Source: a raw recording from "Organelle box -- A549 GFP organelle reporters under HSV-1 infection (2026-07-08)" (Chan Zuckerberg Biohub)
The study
Live A549 human lung adenocarcinoma cells, each well carrying one GFP-tagged organelle marker (SEC61B, TOMM20, TOMM70, PEX3 or ATP1B3), were left uninfected or infected with mCherry-tagged herpes simplex virus 1 at MOI 3 and imaged on a spinning-disk confocal.

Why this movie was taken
It is one of 32 infected fields (wells B4, C4) filmed with PEX3, alongside 18 uninfected fields (wells A4, D4), so that organelle, cell shape, virus signal and nuclei can be compared over time. It was not chosen for what it shows and may be uneventful. Top left: GFP-PEX3, marking peroxisomes (maximum projection, which may not span the whole cell depth). Top right: label-free phase, one plane. Bottom left: the virus's mCherry, which reports infected cells, one plane. Bottom right: Hoechst (DNA), one plane. Seven frames, at 0, 3, 6, 9, 12, 15 and 18 h after virus was added; 0.351 µm per pixel. Cells can move, divide or detach unseen between frames. Contrast is fixed, with gamma 0.7 on fluorescence; bright parts can saturate. Bleaching, drift and focus are uncorrected.

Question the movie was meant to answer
Do peroxisome signal, cell shape, virus signal and nuclei change over 18 h after virus addition, and if so, when and in which cells?

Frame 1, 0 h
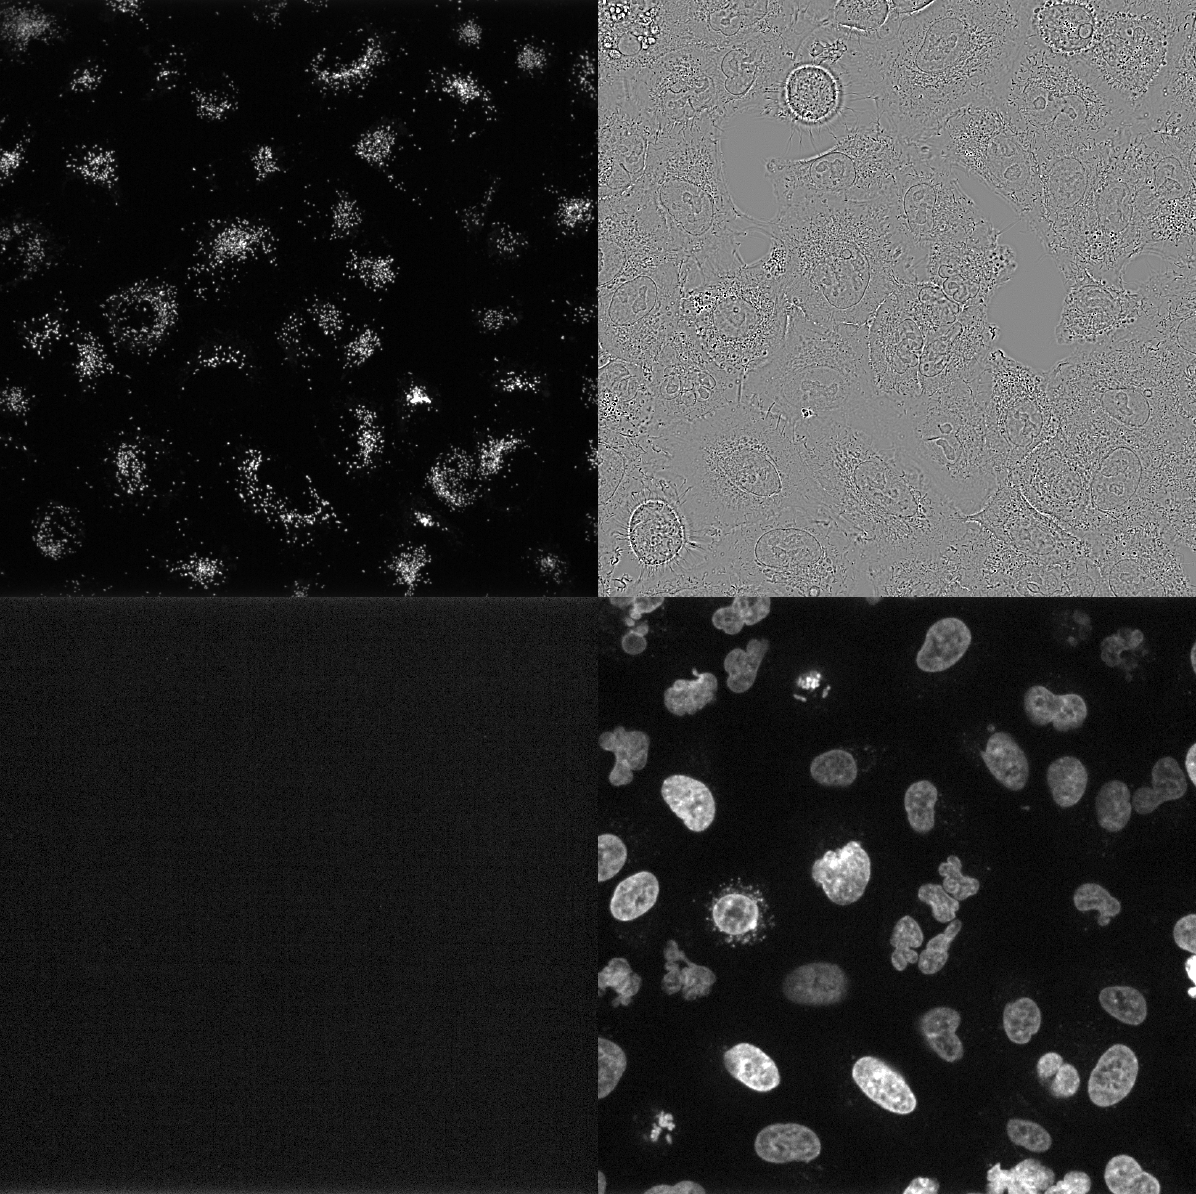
These A549 cells are lung-derived epithelial cells, and their peroxisomes oxidise very-long-chain fatty acids, make ether-lipid precursors and break down hydrogen peroxide. PEX3 sits in the peroxisomal membrane and helps insert other membrane proteins, so GFP-PEX3 reports peroxisome number and position. Peroxisomes also carry MAVS, an antiviral signalling adaptor, and other work links herpesvirus infection to changes in their abundance. HSV-1 delivers its genome to the nucleus, where it is transcribed and replicated and marginalises host chromatin; microtubule and membrane remodelling then usually rounds the cell. The experiment asks whether and when those steps show here.

At 0 h the cells are at baseline. No cell has mCherry signal above background, as expected before viral gene expression; this does not show which cells have taken up virus. Most cells are flat and spread in a nearly continuous sheet with a few gaps, and their peroxisomes are separate puncta gathered beside or around the nucleus. Two rounded cells with condensed chromatin are in mitosis, so early rounding need not mean infection. Many nuclei are already lobed or segmented, possibly from earlier faulty divisions, so that shape cannot later be credited to the virus. One cell has Hoechst-positive specks around its nucleus, perhaps dye in lysosomes.

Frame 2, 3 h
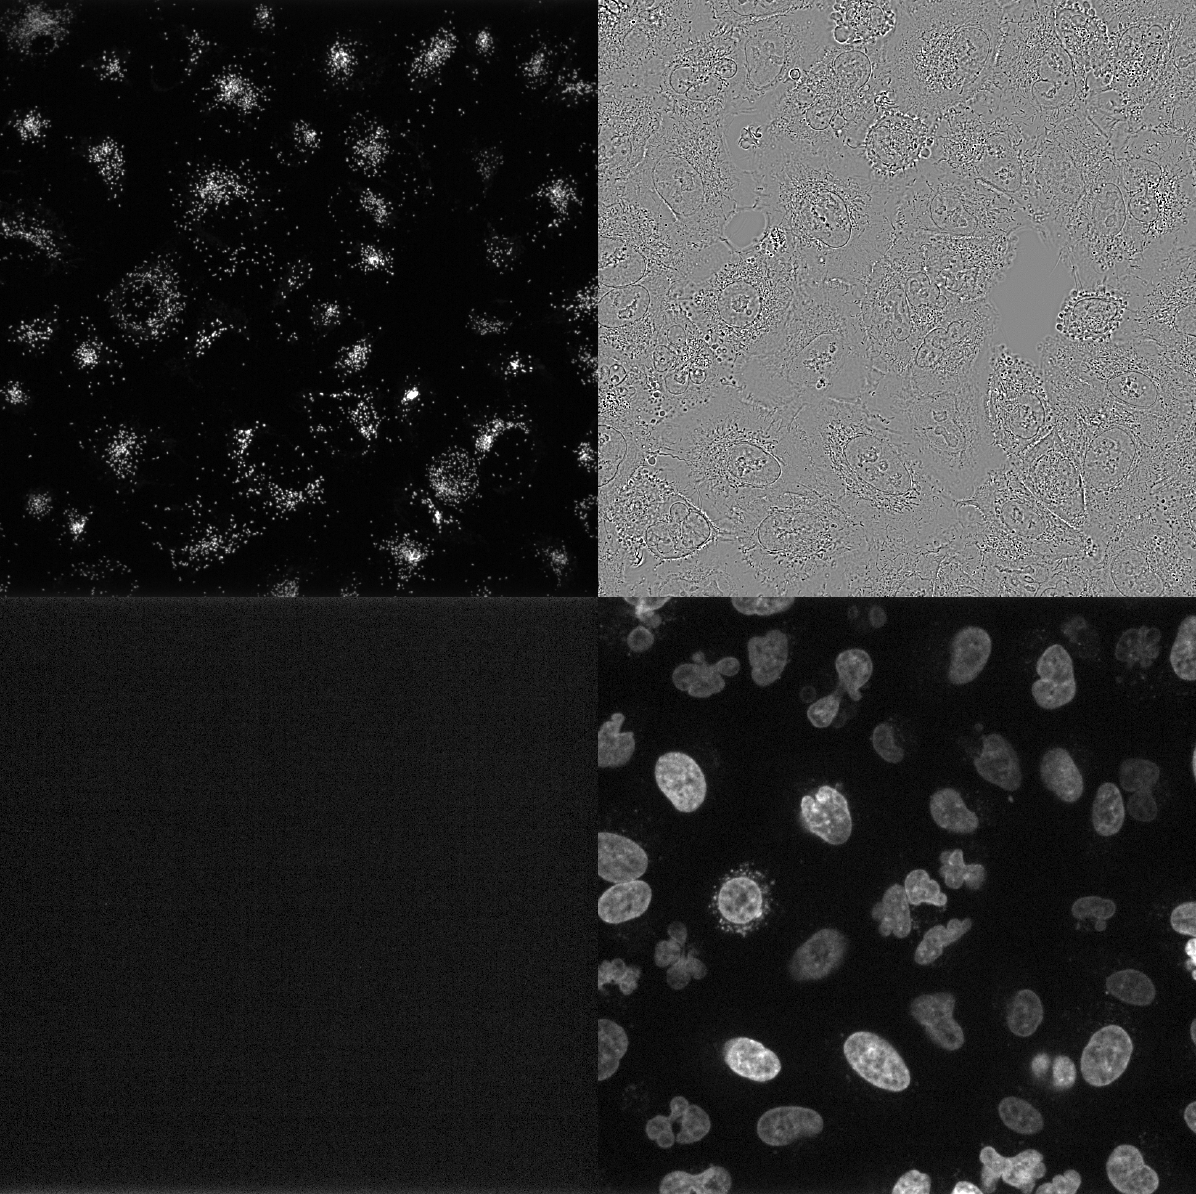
The two cells caught in mitosis have probably left it. At each site the rounded cell is gone, replaced by a spread cell whose chromatin has decondensed into multilobed or linked nuclear pieces, with small separate bodies near the upper one. That supports the earlier guess that faulty division makes this nuclear shape: chromosomes that stay scattered can be wrapped separately as the envelope reforms. With 3 h between frames, identity is inferred, and failed cytokinesis cannot be told from division. Peroxisomes there have regrouped into tighter clusters near the nuclei, probably as interphase microtubules re-formed.

No cell has mCherry signal above background, so the reporter has not yet become detectable, although entry and early viral transcription could be under way. Cells have spread or moved into the gaps. One neighbour of the upper gap has contracted around an uncondensed nucleus, so it is not in mitosis; the cause is unclear. Elsewhere peroxisomes remain separate puncta. Many nuclei have dimmer Hoechst, which bleaching or focus could explain without DNA loss.

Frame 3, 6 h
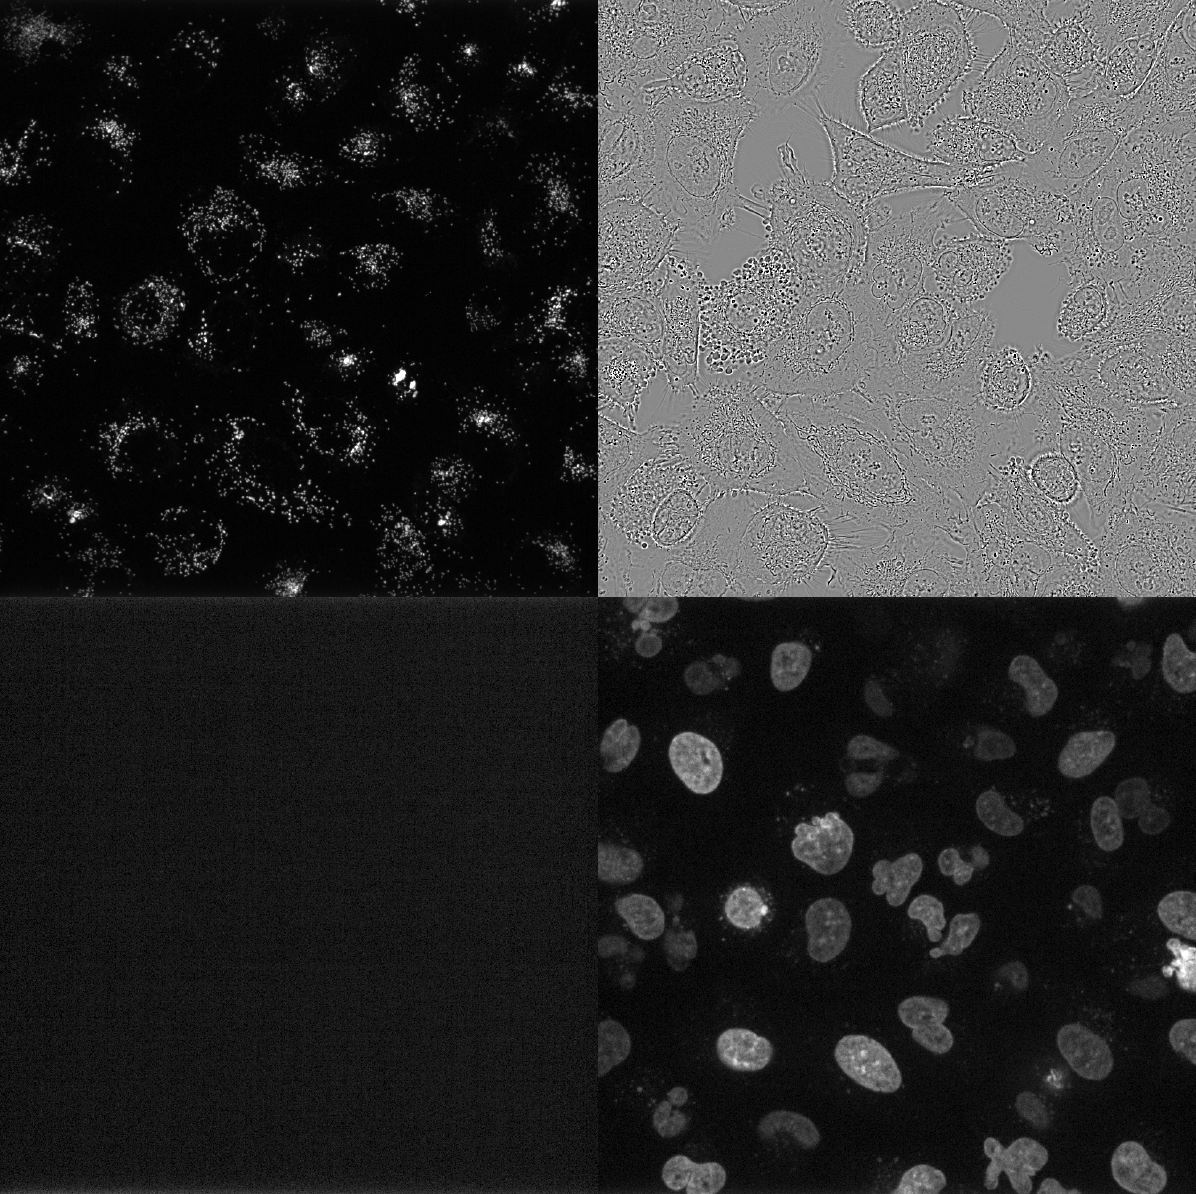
Several cells are losing their spread shape before any virus reporter is detectable. New gaps have opened in the upper sheet, and these cells now have sharp, drawn-in edges with thin retraction fibres, as expected when contractile tension outlasts adhesion. Early HSV-1 cytoskeletal effects are a likely cause: uninfected fields filmed the same way kept closing their gaps over these hours, so imaging stress alone explains it poorly. Without mCherry, though, the retracting cells cannot be matched to infection one by one, and stress in single cells remains possible.

Peroxisomes remain separate puncta, but in several cells they have spread from a cluster into a looser ring around the nucleus, probably through altered microtubule transport or cell shape. One newly rounded cell beside the lower gap is the exception, with its peroxisomes packed into intense clumps.

The cell with Hoechst-positive specks is now filled with large granules, suggesting vesicle accumulation or injury. One bright nucleus has become more scalloped, without clear chromatin margination. A rounded cell lower down contains a small, irregular chromatin mass; death or out-of-plane mitosis are both possible.

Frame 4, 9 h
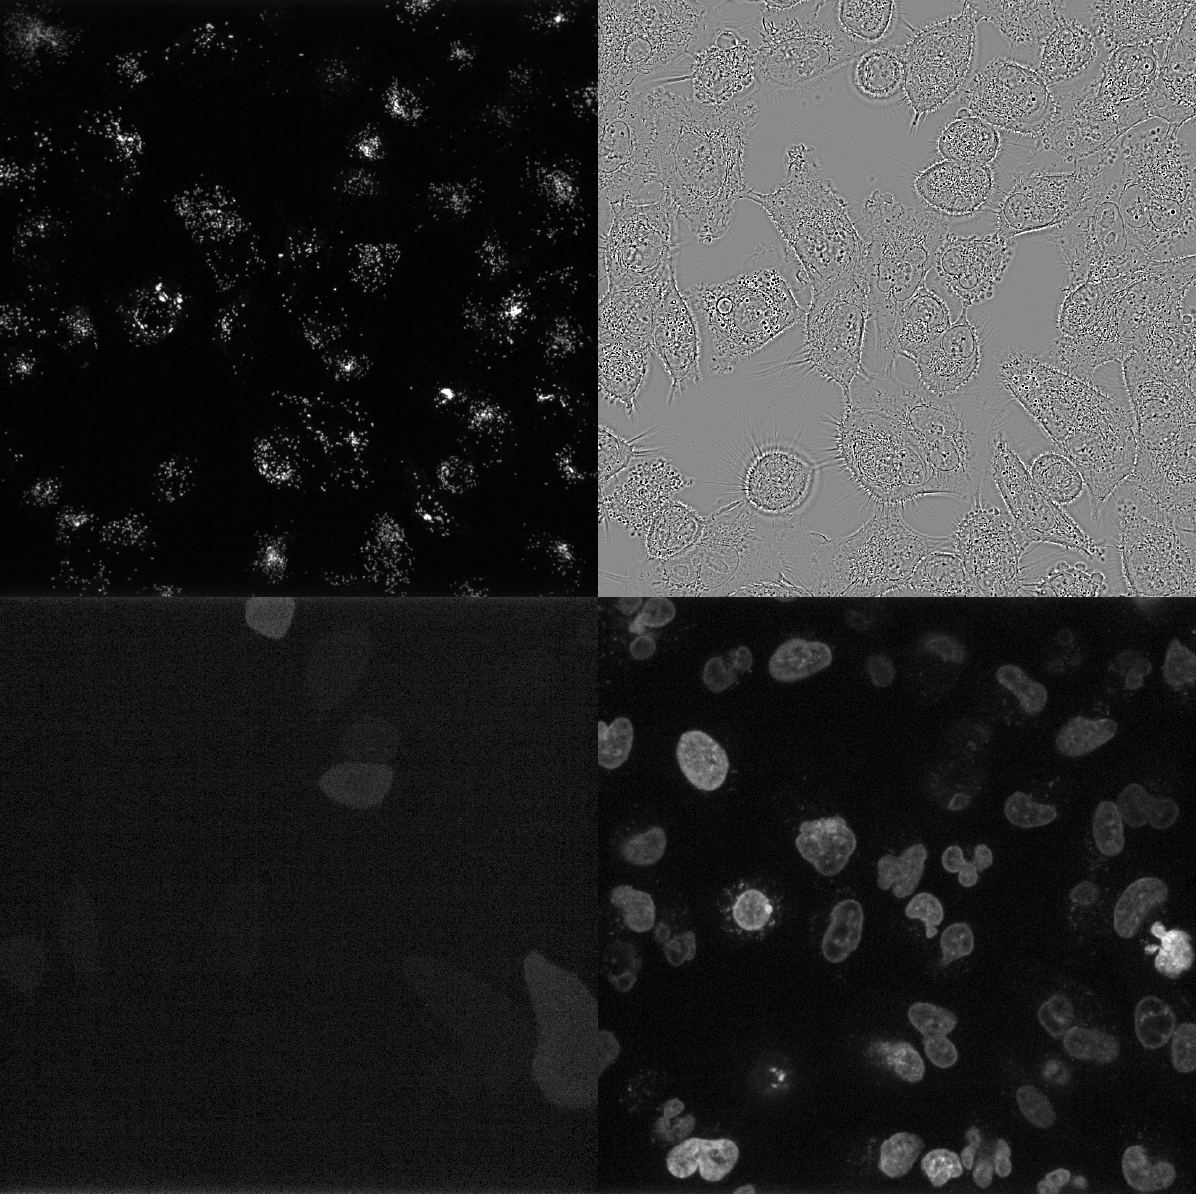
Viral gene expression has become detectable in a minority of cells. Roughly nine now carry weak, uneven mCherry, which probably reflects differences in viral dose and timing, since cells still dark may be infected too. At least four mCherry-positive cells, including the brightest spread cell, have nuclei with chromatin pushed to the rim around a dark interior. This fits viral replication compartments displacing host chromatin, although viral DNA is not itself labelled.

The sheet has opened sharply, with cell-free area rising from about 4% to 14% as more cells contract or round. Uninfected fields stay closed or keep closing, so the retraction probably comes with infection. Both reporter-positive and reporter-negative cells do it, so shape does not identify infection in a single cell. One mCherry-negative cell has rounded at the end of long retraction fibres with only small chromatin specks in plane; mitosis or death are both possible.

Peroxisomes remain mostly separate puncta, even in positive cells, but total PEX3 signal has dropped by about a quarter since 6 h, which uninfected fields do not show; contracted cells with peroxisomes out of range could contribute. The intense clump seen earlier may now lie in a spread, weakly positive cell, perhaps the rounded cell re-flattened. The granular cell has flattened and lost many granules while staying mCherry-negative, so its earlier state was probably reversible stress; some of its peroxisomes have gathered into bright clumps.

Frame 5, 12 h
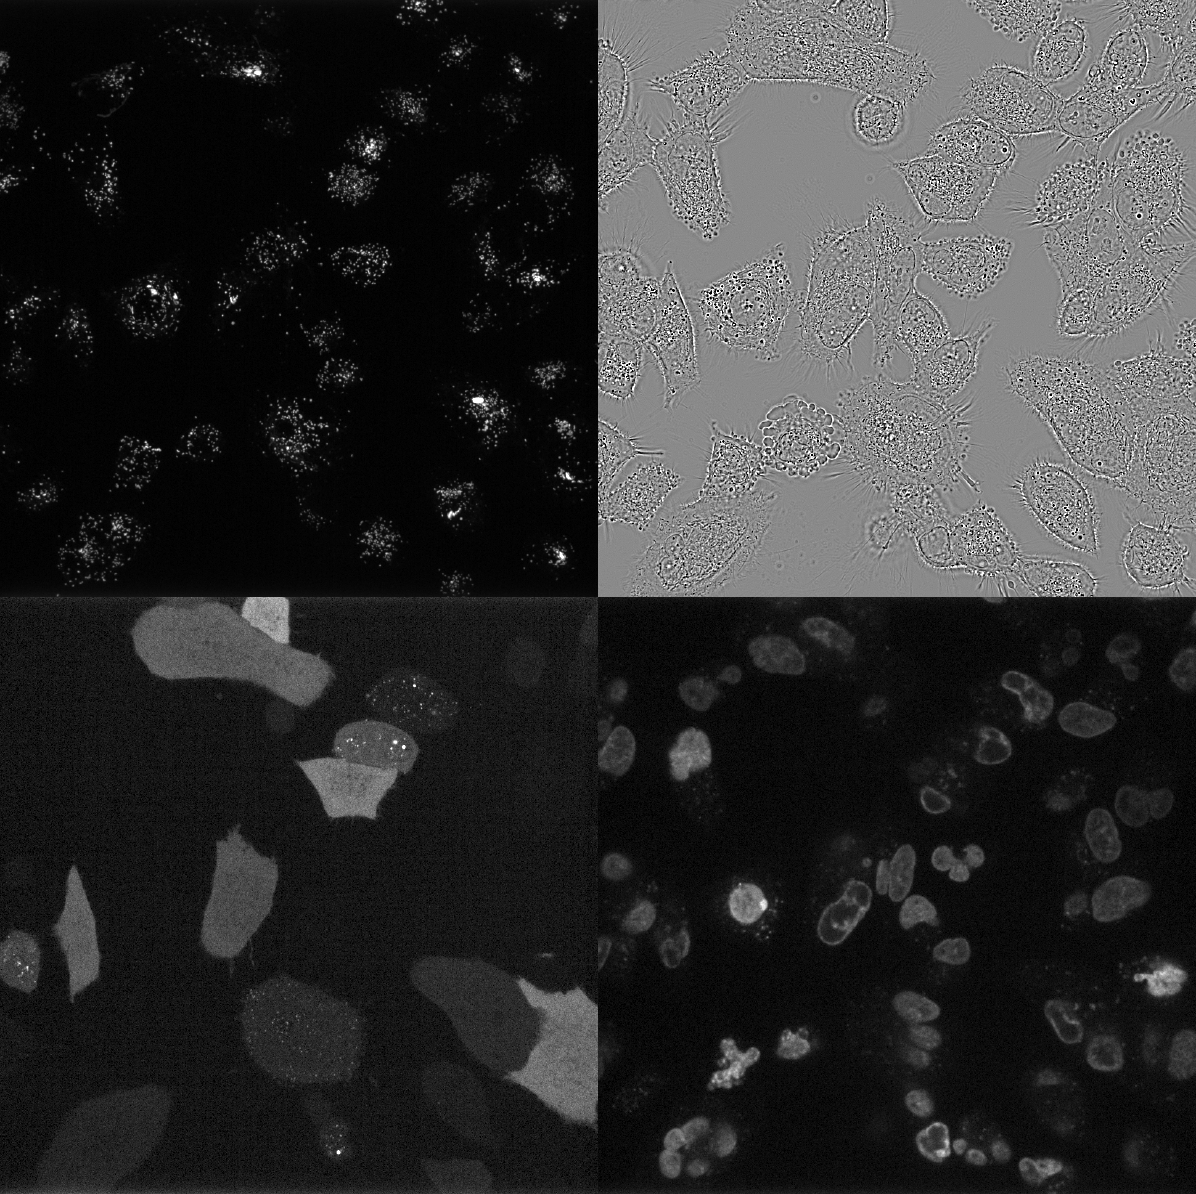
Viral gene expression has accelerated: the brightest cells of 9 h are much brighter, and about 20 cells now carry mCherry at very different levels. In most the reporter is diffuse; several also contain bright puncta, possibly protein assemblies or reporter in endolysosomes. More positive cells, including one central cell, now have chromatin drawn into rims and strands around dark interiors, supporting expanding replication compartments.

Gaps have widened to about a quarter of the field as cells retract, yet two positive cells that were rounded together at 9 h have re-spread with angular edges, so infection has not driven one-way rounding. The long, uniformly positive upper cell appears to hold two nuclei; it could be binucleate or fused.

The mCherry-negative rounded cell has probably divided: two negative cells with bright, lumpy chromatin now occupy its place, favouring mitosis over death, although one is blebbing heavily and may be dying.

Peroxisomes remain mainly separate puncta, with intense clumps in only a few cells. Total PEX3 signal has fallen by more than a quarter since 9 h, to about half its starting level, and fewer puncta are detected. Cells with and without mCherry are about equally dim, so the loss does not follow reporter level. Less PEX3, fewer peroxisomes, or peroxisomes lifted out of range in taller cells could each explain it.

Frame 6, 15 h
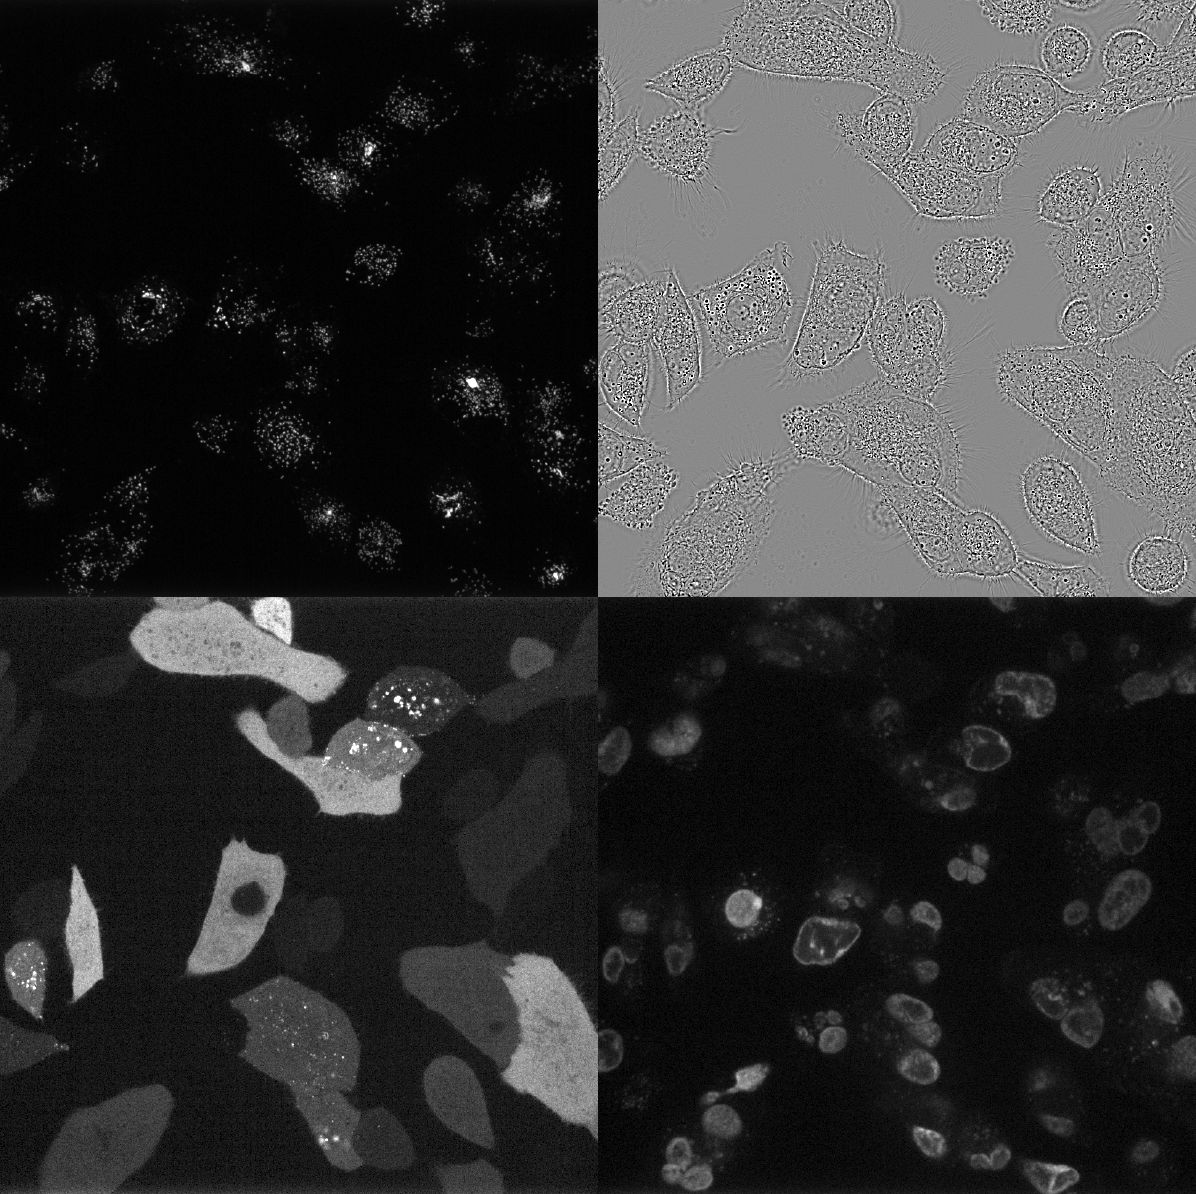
Viral gene expression is now reaching most cells: about 30 carry mCherry, many newly and weakly, while early expressers have brightened further. This staggered rise fits uneven dose or timing, and spread from first-infected cells is possible. In the central cell the chromatin rim now encloses a larger, darker interior, its nuclear area growing from about 280 to 330 µm², and a nucleus in one puncta-rich cell has also enlarged, as expected if replication compartments expand.

The reporter has two patterns. Several bright cells stay mainly diffuse, while in two adjacent cells mCherry puncta have grown into large bodies, with small puncta along their margins, perhaps viral assemblies or endolysosomes. Separate cells, one far from that pair and one near the lower edge, also hold bright bodies, so the pattern is not confined to one contact. The central cell's mCherry-free hole is beside its nucleus and overlies faint Hoechst bodies, so it may be a vacuole or an engulfed or overlapping cell.

The blebbing daughter has probably re-spread with a fragmented nucleus, which weakens the death reading. One bright cell has extended a long process, so infected cells can still protrude. Peroxisomes remain mostly separate puncta, with no consistent shift tracking mCherry; the fall in PEX3 signal has nearly levelled off.

